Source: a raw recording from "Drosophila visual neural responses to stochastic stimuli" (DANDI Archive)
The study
The authors alter ion channel expression in single neuron types of the fruit fly motion-detection circuit and ask how the timing of excitatory and inhibitory inputs sets the speed tuning of motion detection. The direction-selective T4 cells receive excitation from Mi1 and Tm3 and inhibition from Mi4 and CT1.

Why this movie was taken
It is one of many recordings made to measure how single cell types respond to visual stimuli. It shows the optic lobe of a living female fly, by two-photon imaging (930 nm). Tm3 neurons carry GCaMP6f (brighter when calcium rises); the RNAi against the calcium channel cacophony is in Mi1, not in the imaged cells. One grey fluorescence panel; 195 frames over about 60 s, about 0.31 s apart, each the average of 4 raw frames, so faster changes are blurred. Times assume the stated 13 Hz (a header says 3 Hz). The clip is an excerpt (raw frames 7241-8020 of 11577). Which stimulus was shown, and when, is not stored. Frames appear already motion-corrected, which can leave black margins and jumps; stripes or uniform flicker are probably stray light. Contrast is fixed; bleaching is uncorrected; scale and orientation are unknown.

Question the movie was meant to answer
Does the calcium signal of Tm3 neurons change over time during a visual-stimulus session in this fly, and if so where and how?

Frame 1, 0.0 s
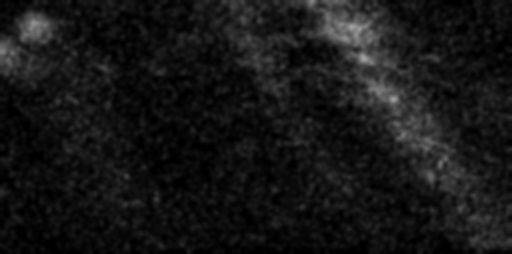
Tm3 neurons are columnar cells of the fly's ON motion pathway, repeated across the medulla's map of visual space. From other work, each cell has its body in the medulla cortex, collects input in the outer medulla layers, chiefly from the lamina cell L1, contacts T4 dendrites in layer 10 and continues to the lobula. Light hyperpolarizes L1, which releases less inhibitory glutamate, so Tm3 depolarizes at brightening; calcium enters and Tm3 excites T4 with acetylcholine, alongside Mi1. Cacophony carries the presynaptic calcium current that drives transmitter release. Here it is targeted only in Mi1, so any change in Tm3 would have to arise indirectly through the circuit. The movie asks whether Tm3 calcium changes during visual stimulation, and in which compartment.

At this moment GCaMP6f is brightest along one oblique, patchy band, which I read as a layer where neurites of many neighbouring Tm3 cells arborize; its small brighter spots may be individual varicosities. A fainter, roughly parallel band is probably another Tm3 layer, and two rounded profiles farther off are probably cell bodies, though the layers cannot be assigned from this view. Brightness mixes indicator level, neurite density and calcium, so one frame cannot separate rest from activity; it serves only as the starting reference.

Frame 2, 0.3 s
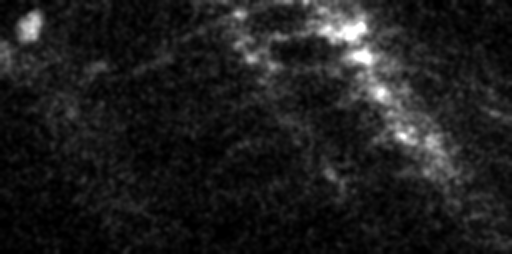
The Tm3 arbors in the main layer look much brighter after one frame, but I would not yet call this a calcium response. Varicosities along the band now stand out as compact bright spots, as they would if calcium had entered many neighbouring columns after a brightening, and GCaMP6f can rise within 0.3 s. However, the band's far end has dimmed, one probable cell body has become smaller and sharper while its neighbour has faded, and fine neurites have appeared. Calcium does not reshape a soma, so the brain has probably moved slightly through the focal plane, or moved less during this averaged frame. A calcium rise could be superimposed on that.

The sharper view supports the layered reading: thin Tm3 processes bridge the two bands, and a faint strand runs from the weaker band toward the cell bodies, probably columnar axons or cell-body fibres. If these spots later rise and fall while the anatomy stays fixed, that would favour calcium.

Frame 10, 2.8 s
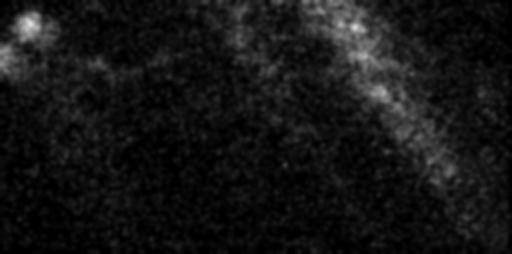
The Tm3 columns at the leading end and middle of the main layer probably take up some calcium at 1.8 s, while the rest of this interval mixes that with movement of the brain. Varicosities are compact at 0.3 and 1.2 s and blurred at 0.6 and 1.5 s, in step with the probable cell body becoming small and sharp or round and soft, and the bridging neurites come and go with them. In flies, muscle contractions in the head commonly move the brain, a likely cause of that sharpening.

The summed signal of the arbors behaves differently from their sharpness. The main layer stays above its starting level at 0.6 and 0.9 s although the cell body is soft. At 1.8 s its leading end then gains about half in one frame, back to the 0.3 s level, with the weaker layer rising beside it, while the cell body gains only about a fifth and the far stretch little. The signal is fading by 2.2 s and mostly back by 2.5-2.8 s, which suits a brief calcium rise. The cell body also sharpens slightly at 1.8 s, so focus contributes and I hold this only as a candidate.

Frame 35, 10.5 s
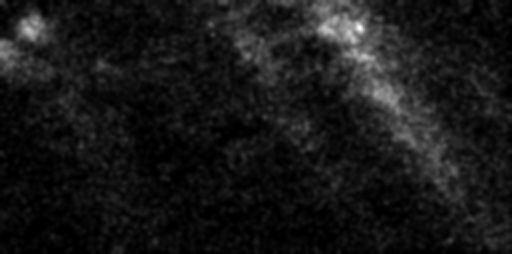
The Tm3 columns at the leading end of the main layer probably take up calcium briefly twice here, at 7.7 and 10.2 s. From 7.1 to 7.7 s the leading end about doubles, and from 9.5 to 10.2 s it doubles again, more strongly, with a few patches reaching saturation; each rise is already fading in the next frame. The probable cell body hardly changes in brightness from 7.1 to 7.7 s or from 9.8 to 10.2 s, and at 10.2 s it is softer than at 9.8 s, so sharper focus explains the second rise poorly. The weaker layer gains beside the leading end both times, as expected if both arbors of the same columns are depolarized.

At 4.0 s a different stretch leads: the middle of the layer gains about half over 0.6 s while the leading end barely changes. Neighbouring columns view neighbouring points in space, so activity in different columns could produce this, but tilt through the focal plane is a rival for a change confined to one stretch. Between these rises, at 5-7 and 9.2 s, both layers are dim. A bridge is visible at 6.8 s while the main layer stays dim, so focus alone does not set the layer's brightness.

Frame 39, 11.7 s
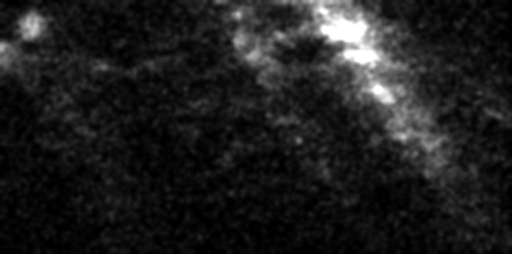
Several neighbouring Tm3 columns probably took up calcium here, the strongest candidate response so far. After dimming at 11.1 s, the main layer begins to brighten at 11.4 s, and by 11.7 s a row of compact patches at its leading end is saturated, so their peak is underestimated. GCaMP6f can rise this quickly if light-driven loss of glutamate inhibition from L1 depolarizes Tm3.

The useful comparison is 10.8 s, when the optical section looks similar: the cell body is compact, the bridge between layers is visible and patches sit at nearly the same sites, but much dimmer. The cell body is no brighter at 11.7 s, so focus alone explains the gain less well than before. The weaker layer also brightens modestly beside these patches, as expected if calcium rises in two arbors of the same columns, while the main layer's far end stays dim.

Caution remains: the strong signal occupies one frame, a small tilt could favour this end, and no stimulus timing is available to test it.

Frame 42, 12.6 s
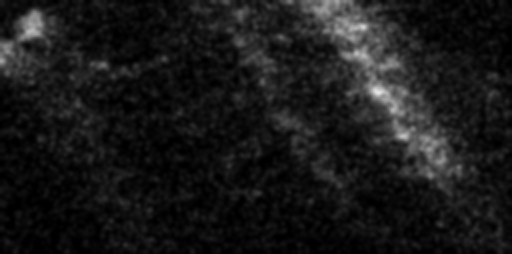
The Tm3 columns at the main layer's leading end probably finish a brief calcium transient here. Their patches stay saturated at 12.0 s, fall sharply by 12.3 s and are near their earlier level by 12.6 s, so the strong signal lasts two frames. A fall over about 0.6 s suits GCaMP6f once calcium entry stops and calcium is pumped out and buffered. The probable cell body changes the other way, becoming brighter and more compact at 12.3 s while the arbors fade, so simple defocus or a general loss of light explains the fall poorly. Its gain is modest and partly sharpening, but a delayed somatic calcium rise is possible.

The far stretch of the layer makes most of its rise at 12.0 s, when the leading end is already near its peak, and partly persists at 12.6 s. Neighbouring columns may have been driven slightly later, as when brightening reaches different points of visual space at different times. Tilt remains a rival: the weaker layer also fades near the leading end and becomes traceable beside the far stretch, and the bridge between the layers is lost.

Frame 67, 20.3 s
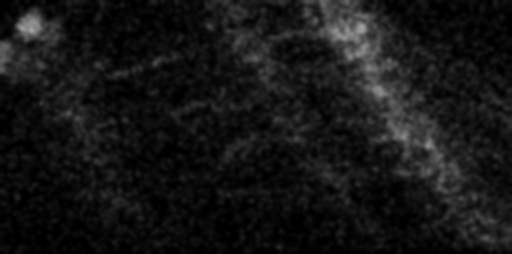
The Tm3 columns show no strong transient here, only modest calcium rises at the leading end of the main layer. The layer is dim at 13.8 s, a mid-layer patch recovers by 15.1 s, and the leading end is moderately bright at 16.6 s before weakening by 17.2 s. The probable cell body is compact and the bridge visible at 16.6 s, so focus explains much of that rise. From 17.5 s the leading end brightens again over about a second, peaks at 18.5 s and is low by 19.4 s. Sharper focus helps at 18.5 s, but at 17.8 and 18.2 s the signal is already up while the cell body is soft, so some calcium entry is likely. This stays well below the transient at 12.0 s, and the far stretch hardly follows.

At 18.5 and 20.3 s the section cuts along several thin processes crossing between the cell bodies and the layers, probably columnar Tm3 axons. A faint third band lies nearer the cell bodies. If it is also Tm3 arbor, the main layer, farthest from the somata, is probably the deep medulla, where Tm3 contacts T4, and the faint bands would be outer-medulla input layers.

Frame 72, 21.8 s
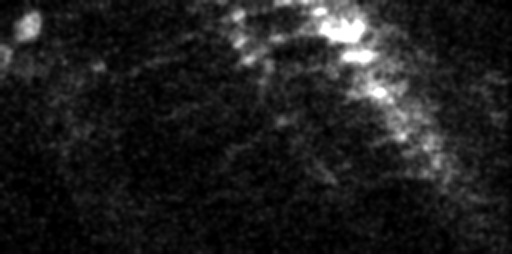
Tm3 neurons probably take up calcium again in the same neighbouring columns that responded at 11.7 s, making a repeatable response more convincing. The leading end of the main layer is already brightening at 21.5 s, although the probable cell body is still soft, and by 21.8 s its patches are saturated. The best control is 20.9 s, when the cell body is equally compact, the bridge is visible and the same patches are present, but far dimmer. Sharper focus adds to the jump at 21.8 s but does not readily explain its size.

Spots in the weaker layer also brighten well beyond their 20.9 s level, as expected if depolarization spreads through both arbors of the same cells. The cell body gains little; insect somata sit off the main signalling path, so calcium there often changes weakly.

The roughly 10 s spacing could reflect a repeating stimulus, but two events without stimulus timing cannot show that. Mid-layer columns brighten less, while the far end stays dim.

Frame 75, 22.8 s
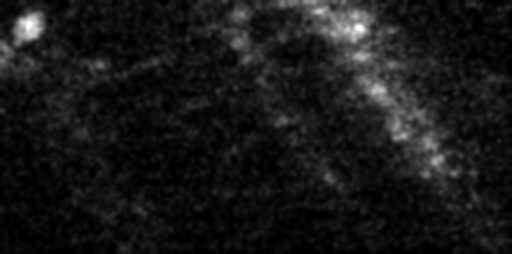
The Tm3 columns that took up calcium at 21.8 s now recover, completing a second brief transient much like the first. Patches at the main layer's leading end stay saturated at 22.2 s, weaken by 22.5 s and have lost most of their gain by 22.8 s, a decline of about 0.6 s that fits calcium clearance and GCaMP6f unbinding. The 22.8 s section resembles that at 21.8 s, and weaker-layer spots occupy nearly the same sites but have faded. Defocus or a general loss of light therefore explains the fall poorly.

The probable cell body instead keeps brightening as the arbors fade, and at 22.8 s is about a third brighter than at 21.8 s with a profile of similar size. A similar delayed gain followed the first transient, so calcium may rise later and more slowly in the soma than in the arbors.

The leading end, middle and far stretch all reach their maximum together at 22.2 s. This transient therefore gives little support to successive activation across visual space, and the blur of the layers and cell body at 22.2 s limits any finer ordering.

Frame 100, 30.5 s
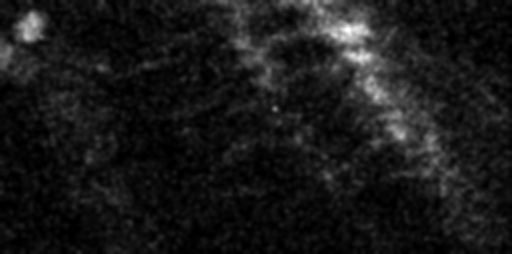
Tm3 neurons stay near their low, post-transient level for several seconds, and then the columns at the main layer's leading end brighten again, only moderately. At 25.2 s the probable cell body is compact and bright but the layer's patches are weak, so this low level is not simply defocus. The leading end gains signal at 28.0 and 29.2 s although the cell body is softer and dimmer, and by 30.5 s its patches are brighter than at 22.8 s, again without a brighter cell body. Some calcium entry is therefore possible, but this gradual rise is weaker than the transients at 11.7 and 21.8 s.

The optical section has also shifted: at 30.5 s thin Tm3 processes clearly join the two layers, and the weaker layer gains signal there, so sharper focus probably contributes. If the earlier 10 s spacing is real, the next strong transient should come near 32 s, which offers a useful test.

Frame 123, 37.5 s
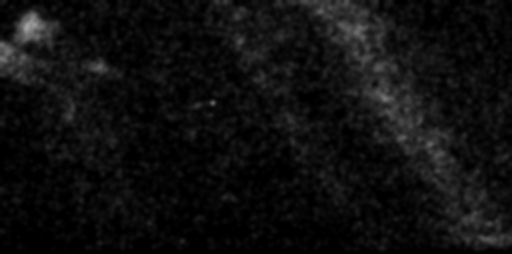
Tm3 neurons probably take up calcium strongly again at 32.0 s, almost exactly when the 10 s rhythm predicted. From 31.1 to 32.0 s the columns at the main layer's leading end more than double in signal and their patches saturate, and the weaker layer rises beside them. They have lost half their gain about 0.6 s later and are back near their earlier level by 32.9-33.2 s. The probable cell body becomes somewhat brighter and sharper at 32.0 s, so focus may add to the peak, but at 32.9 s it is compact and much brighter while the leading end has already faded. Focus therefore does not explain the transient. The brightness of the cell body outlasts that of the arbors, as after the first two transients.

The rise is ordered along the layer: the leading end peaks at 32.0 s, the middle at 32.3 s and the far stretch at 32.6 s, and the most distant spots still stand out at 33.8 s. Columns viewing neighbouring points may be driven in turn, though tilt could imitate this. From 35.1 s the layers are dim, with slight recovery at 36.3-36.6 s. By 37.5 s arbors and cell body are all dim and the bridges are lost, so movement probably adds to this low level.

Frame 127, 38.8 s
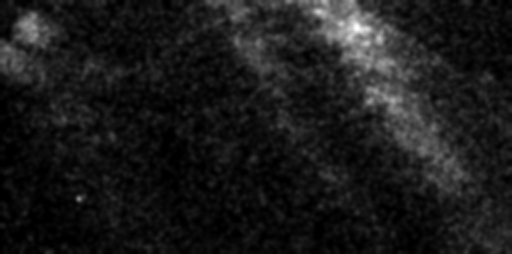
The Tm3 columns from the leading end to the middle of the main layer may begin to take up calcium at 38.8 s, after a brightening at 38.2 s that is mostly focus. At 38.2 s the patches sharpen and the bridges return, but the probable cell body also becomes compact and bright, and all of this is lost by 38.5 s. At 38.8 s the layer instead brightens broadly while the cell body stays soft and is no brighter than at 37.5 s, and the bridges remain indistinct. The weaker layer gains signal beside the leading end as well, as expected if both arbors of the same cells are depolarized.

This contrast favours some calcium entry, but it rests on one frame. The far end fades as the rest brightens, so tilt into a denser part of the arbor could also explain it. It also comes about 3 s before the 10 s rhythm would predict, so a response here would weaken a strict rhythm.

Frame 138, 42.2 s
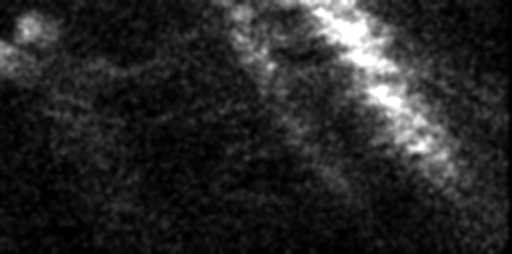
Tm3 neurons probably take up calcium again at 42.2 s, in the broadest response so far. Patches saturate from the main layer's leading end through its middle, and the far stretch brightens more than in any earlier transient, so more columns seem to be driven together, perhaps because brightening covers more of visual space. The weaker layer also gains beside them, as expected if both arbors of the same cells depolarize.

Focus explains this poorly. At 41.5 s the probable cell body is compact and the bridges are clear, yet the layers are dim; by 42.2 s the cell body is softer and dimmer. At 40.9 s the section resembles 42.2 s, but the same patches are much weaker. The tissue between layers stays dark, which argues against stray light.

The rise at 38.8 s did not end at once: the leading end and the weaker layer stay moderately bright, with fluctuations, until 40.9 s and dim only at 41.2-41.5 s. A lower, longer period of calcium entry may therefore precede the strong peak. Strong responses at 12.0, 22.2, 32.0 and 42.2 s fit a repeating drive about every 10 s, probably the stimulus, though its timing is unknown.

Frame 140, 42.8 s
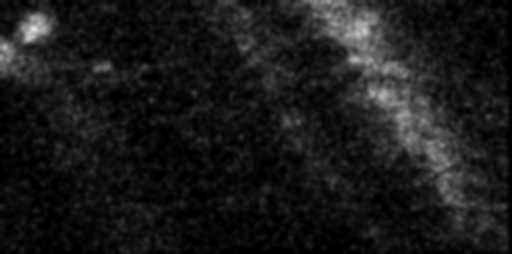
The Tm3 columns now recover, completing the fourth strong transient with a decline much like those at 12.0 and 22.2 s. Main-layer patches fall below saturation over much of the leading end by 42.5 s and are dim throughout by 42.8 s, a fall of about 0.6 s that fits calcium clearance and GCaMP6f unbinding. The weaker layer fades too, as expected if both arbors of the same cells recover together. The probable cell body moves the other way, becoming compact and about a third brighter at 42.5 s and staying brighter than at 42.2 s at 42.8 s, so neither a general loss of light nor simple defocus explains the fall well. This delayed gain has now followed each strong transient, which makes a slower calcium rise in the soma more plausible, although sharper focus contributes at 42.5 s.

The leading end weakens first: mid-layer patches are still near saturation at 42.5 s, and the far stretch also keeps more of its signal. However, bridges and thin processes sharpen at 42.5 s and are mostly lost at 42.8 s, so the section shifted, and tilt could produce part of this order.

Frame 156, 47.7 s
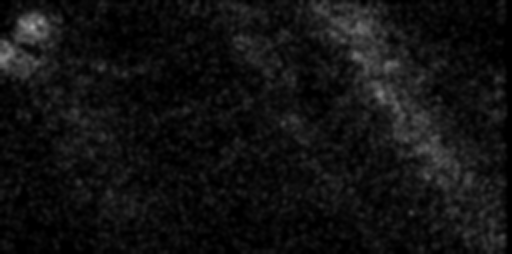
Tm3 neurons mostly rest between strong responses here, with at most a modest calcium rise near 45.2 s. Mid-layer varicosities sharpen at 44.3 s, but the probable cell body is compact and bright then too, so focus explains that. At 45.2 s the main layer brightens more broadly from its leading end through the middle while the cell body is slightly dimmer, leaving room for weak calcium entry in several columns. It stays far below the 42.2 s response, the weaker layer hardly follows, and it is gone by 46.2 s, so I would not count it as a transient.

By 47.7 s both layers are dim and diffuse, while the cell body is broader and softer and its neighbour clearer. The section probably now cuts the somata at a different depth, so movement explains much of this low level; bleaching is too slow for the drop between 45.2 and 46.2 s. A strong response near 52 s would support the roughly 10 s rhythm.

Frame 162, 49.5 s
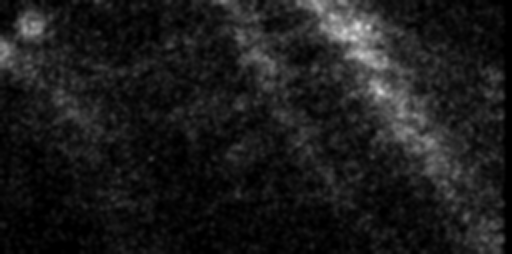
Tm3 neurons probably begin a modest, broad calcium rise at 49.5 s. Between 49.2 and 49.5 s the main layer brightens from its leading end through the middle and toward the far stretch, and the weaker layer gains along much of its length, as expected if both arbors of many columns depolarize together. The probable cell body instead becomes softer and dimmer, so a general gain in light explains this poorly.

Earlier changes look mostly like movement: at 48.3 s the cell body turns compact and bright as thin processes and a leading-end patch sharpen, and the smaller layer gain at 48.6 s partly fades by 48.9 s.

Caution remains because the rise rests on one frame, and the faint third band also gains while the soma becomes ring-like, perhaps a section through its nucleus. It resembles 38.8 s, about 3 s before a strong response, so a weaker response may precede the main one in each cycle. The test near 52 s still stands.

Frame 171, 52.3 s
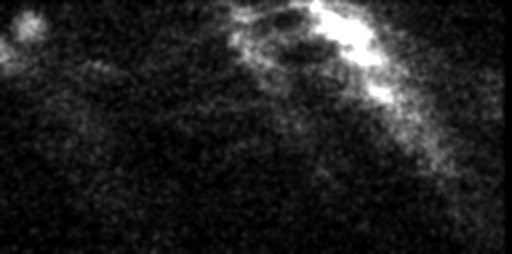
Tm3 neurons probably take up calcium strongly again at 52.3 s, passing the test I set. The columns at the main layer's leading end and one mid-layer site saturate, about 10 s after the 42.2 s response. With strong responses at 12.0, 22.2, 32.0, 42.2 and 52.3 s, spaced by 9.8-10.2 s, a regularly repeating drive is now well supported; the stimulus is the likely source, though its timing is not stored.

The peak follows a build-up. The 49.5 s rise was gone by 50.5 s, but from 50.8 s the leading end and weaker layer climb again to a moderate level at 51.1-52.0 s, so calcium entry probably began more than a second before the peak. Focus does not explain the last step: at 51.7 s the probable cell body is compact and the patches are sharp, but by 52.3 s the cell body is softer while the patches have broadened and merged. The weaker layer and a bridging neurite brighten beside them, as expected if depolarization spreads through whole columnar cells. The far end stays dim at this moment, so fewer columns respond than at 42.2 s, or they respond later, or tilt hides them.

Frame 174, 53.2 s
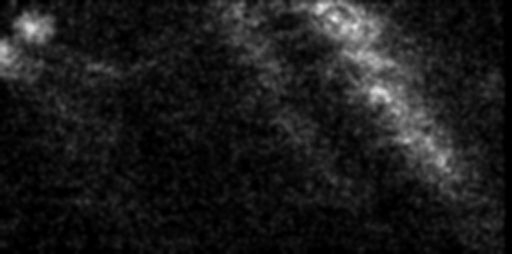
The Tm3 columns now recover, completing a fifth strong transient that fades more slowly than those at 12.0 and 42.2 s. Leading-end patches remain saturated at 52.6 s, are still partly saturated at 52.9 s and by 53.2 s are much weaker but above their resting level. Half of the gain is lost about 0.7 s after the peak, compared with roughly 0.3 s at 12.0 and 42.2 s. Calcium clearance and GCaMP6f unbinding still suit the fall, but calcium entry probably lasted longer this time. The weaker layer fades beside the leading end, as expected if both arbors of the same cells recover.

The probable cell body brightens as the arbors fade, reaching about half again its 52.0 s level by 52.9 s and staying bright at 53.2 s although soft. Defocus or a general loss of light therefore explains the arbor fall poorly, and a slow, delayed calcium rise in the soma is likely.

Recovery is uneven: the far stretch peaks only at 52.9-53.2 s, so the far columns dim at 52.3 s responded later, perhaps because the stimulus reached their part of visual space later. Tilt remains a rival, since the bridges disappear and the weaker layer becomes traceable beside the far stretch.

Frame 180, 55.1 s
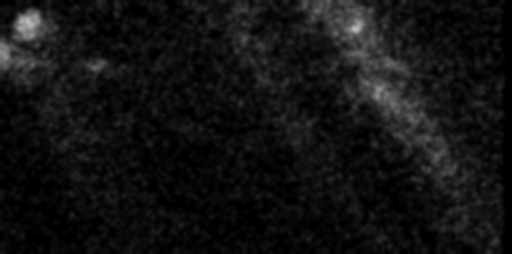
The Tm3 columns settle back to a low level after the fifth transient, with the far stretch of the main layer probably last to recover. At 53.5 and 54.5 s the optical section looks similar: the probable cell body is compact and bright, and patches stand out in the layers. Between those moments the far-stretch spots weaken, while the middle and leading end change little. A general loss of light would not produce that pattern, so it modestly supports later activity, and later calcium clearance, in the far columns; a small tilt could still contribute.

The cell body stays about a quarter or more brighter than just before the transient, whether its profile is soft or sharp, while the arbors are already low. That suits calcium lingering in the soma for seconds after it has left the arbors, though a lasting small shift in depth could do the same.

The other changes look like movement. The layers turn diffuse at 53.8-54.2 and 54.8 s as the cell body softens, and the patches sharpen with it at 54.5 s, so I would not call that a new response. By 55.1 s both layers are dim, which suits Tm3 arbors resting between strong responses.

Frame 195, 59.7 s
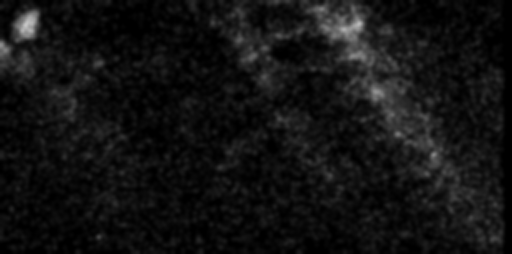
Tm3 neurons probably take up calcium from 58.5 to 59.4 s in the columns that led the earlier transients. The arbors are very dim at 57.8 s, although the probable cell body is compact and bright. Between 58.2 and 58.5 s the leading end then doubles while the cell body turns softer and dimmer, and the weaker layer rises beside it. The signal stays moderately high, without the broad saturation of the strong transients, until 59.4 s and is nearly back at its low level by 59.7 s although the cell body is compact again, so focus explains neither change well. The broader mid- and far-layer gain at 56.6 s coincides with larger, rounder somata, so movement may account for much of it.

The rise begins about 4 s before the next strong response would be due, like the moderate rises from 38.8 and 49.5 s, which came about 3 s before, supporting a weaker phase within each cycle. The clip ends too early to test the main one.

Overall, Tm3 calcium probably does change: brief rises in the arbors, strongest in a few neighbouring columns, with a slower, smaller rise in a soma, recurring every 10 s if 13 Hz is correct. Without stimulus timing or a control fly, neither the stimulus nor the Mi1 knockdown can be assigned as cause.

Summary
Tm3 neurons are columnar ON cells. From other work, light hyperpolarizes L1, relieving glutamate inhibition, so Tm3 depolarizes, takes up calcium and excites T4 in medulla layer 10 (PMC5435463). Here GCaMP6f marks a main layer of Tm3 arbors, a weaker layer and a faint third band nearer the probable somata. The main layer is the deepest, so probably where Tm3 meets T4. Five strong transients probably occurred, peaking at 12.0, 22.2, 32.0, 42.2 and 52.3 s, always strong at one end of the main layer and broadest at 42.2 s. The leading end roughly doubled to tripled over its resting signal, with peaks underestimated by saturation, and lost half its gain in about 0.3-0.7 s, consistent with calcium clearance and indicator unbinding. The weaker layer rose with it. One probable soma brightened later and stayed bright for seconds. Weaker rises (1.8, 7.7, 10.2, 18.5, 29-30.5, 38.8-40.9, 49.5 and 58.5 s) lie on a background of brain movement, which sharpened and blurred soma, neurites and arbors throughout.

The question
Probably yes. Tm3 calcium rises briefly in the arbors about every 10.1 s, mostly in a few neighbouring columns of the main layer, with smaller signals in the weaker layer and probably a slow one in the soma. The arbors fade while the soma is as sharp or brighter, and soma sharpness and position show no 10 s rhythm, so movement does not explain the transients, although it prevents reliable amplitudes. Three other Tm3 flies from the same dataset (with altered channels in Tm3) also show a rhythm of about 10 s, there as rises lasting about 5 s. That points to a shared stimulus schedule, but its timing is not stored. Two other flies with the same Mi1 knockdown show no clear 10 s rhythm, and no control fly was available, so the movie says nothing about the effect of the knockdown. At 3 Hz the interval would be about 44 s.

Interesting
Moderate signal precedes each strong peak for up to about 4 s (from 7.7, 18.5, 29, 38.8 and 49.5 s, and again from 58.5 s), mainly at the leading end and in the weaker layer. Each cycle may hold a stimulus epoch of several seconds whose end, or a bright moment near its end, drives the peak. Moderate confidence in the rise, low in its cause. Align many cycles to recorded stimulus times and track movement with a calcium-insensitive red marker.

Far columns peaked later than the leading end at 32.0 and 52.3 s (by about 0.6-0.9 s), but in the same frame at 12.0, 22.2 and 42.2 s. Columns may be driven in turn by a varying stimulus, but a delay that changes argues against a fixed sweep, and tilt remains a rival. Low confidence. Map each column's receptive field and image several planes.

The soma brightened by about 30% or more within a second after all five transients, more than at any other phase of the cycle, and faded over seconds. Somatic calcium may follow the arbors slowly, as expected for a compartment off the main signalling path. Moderate to low confidence, because a stimulus-locked shift in depth could mimic it. Image single labelled Tm3 cells in volume with voltage and calcium indicators.

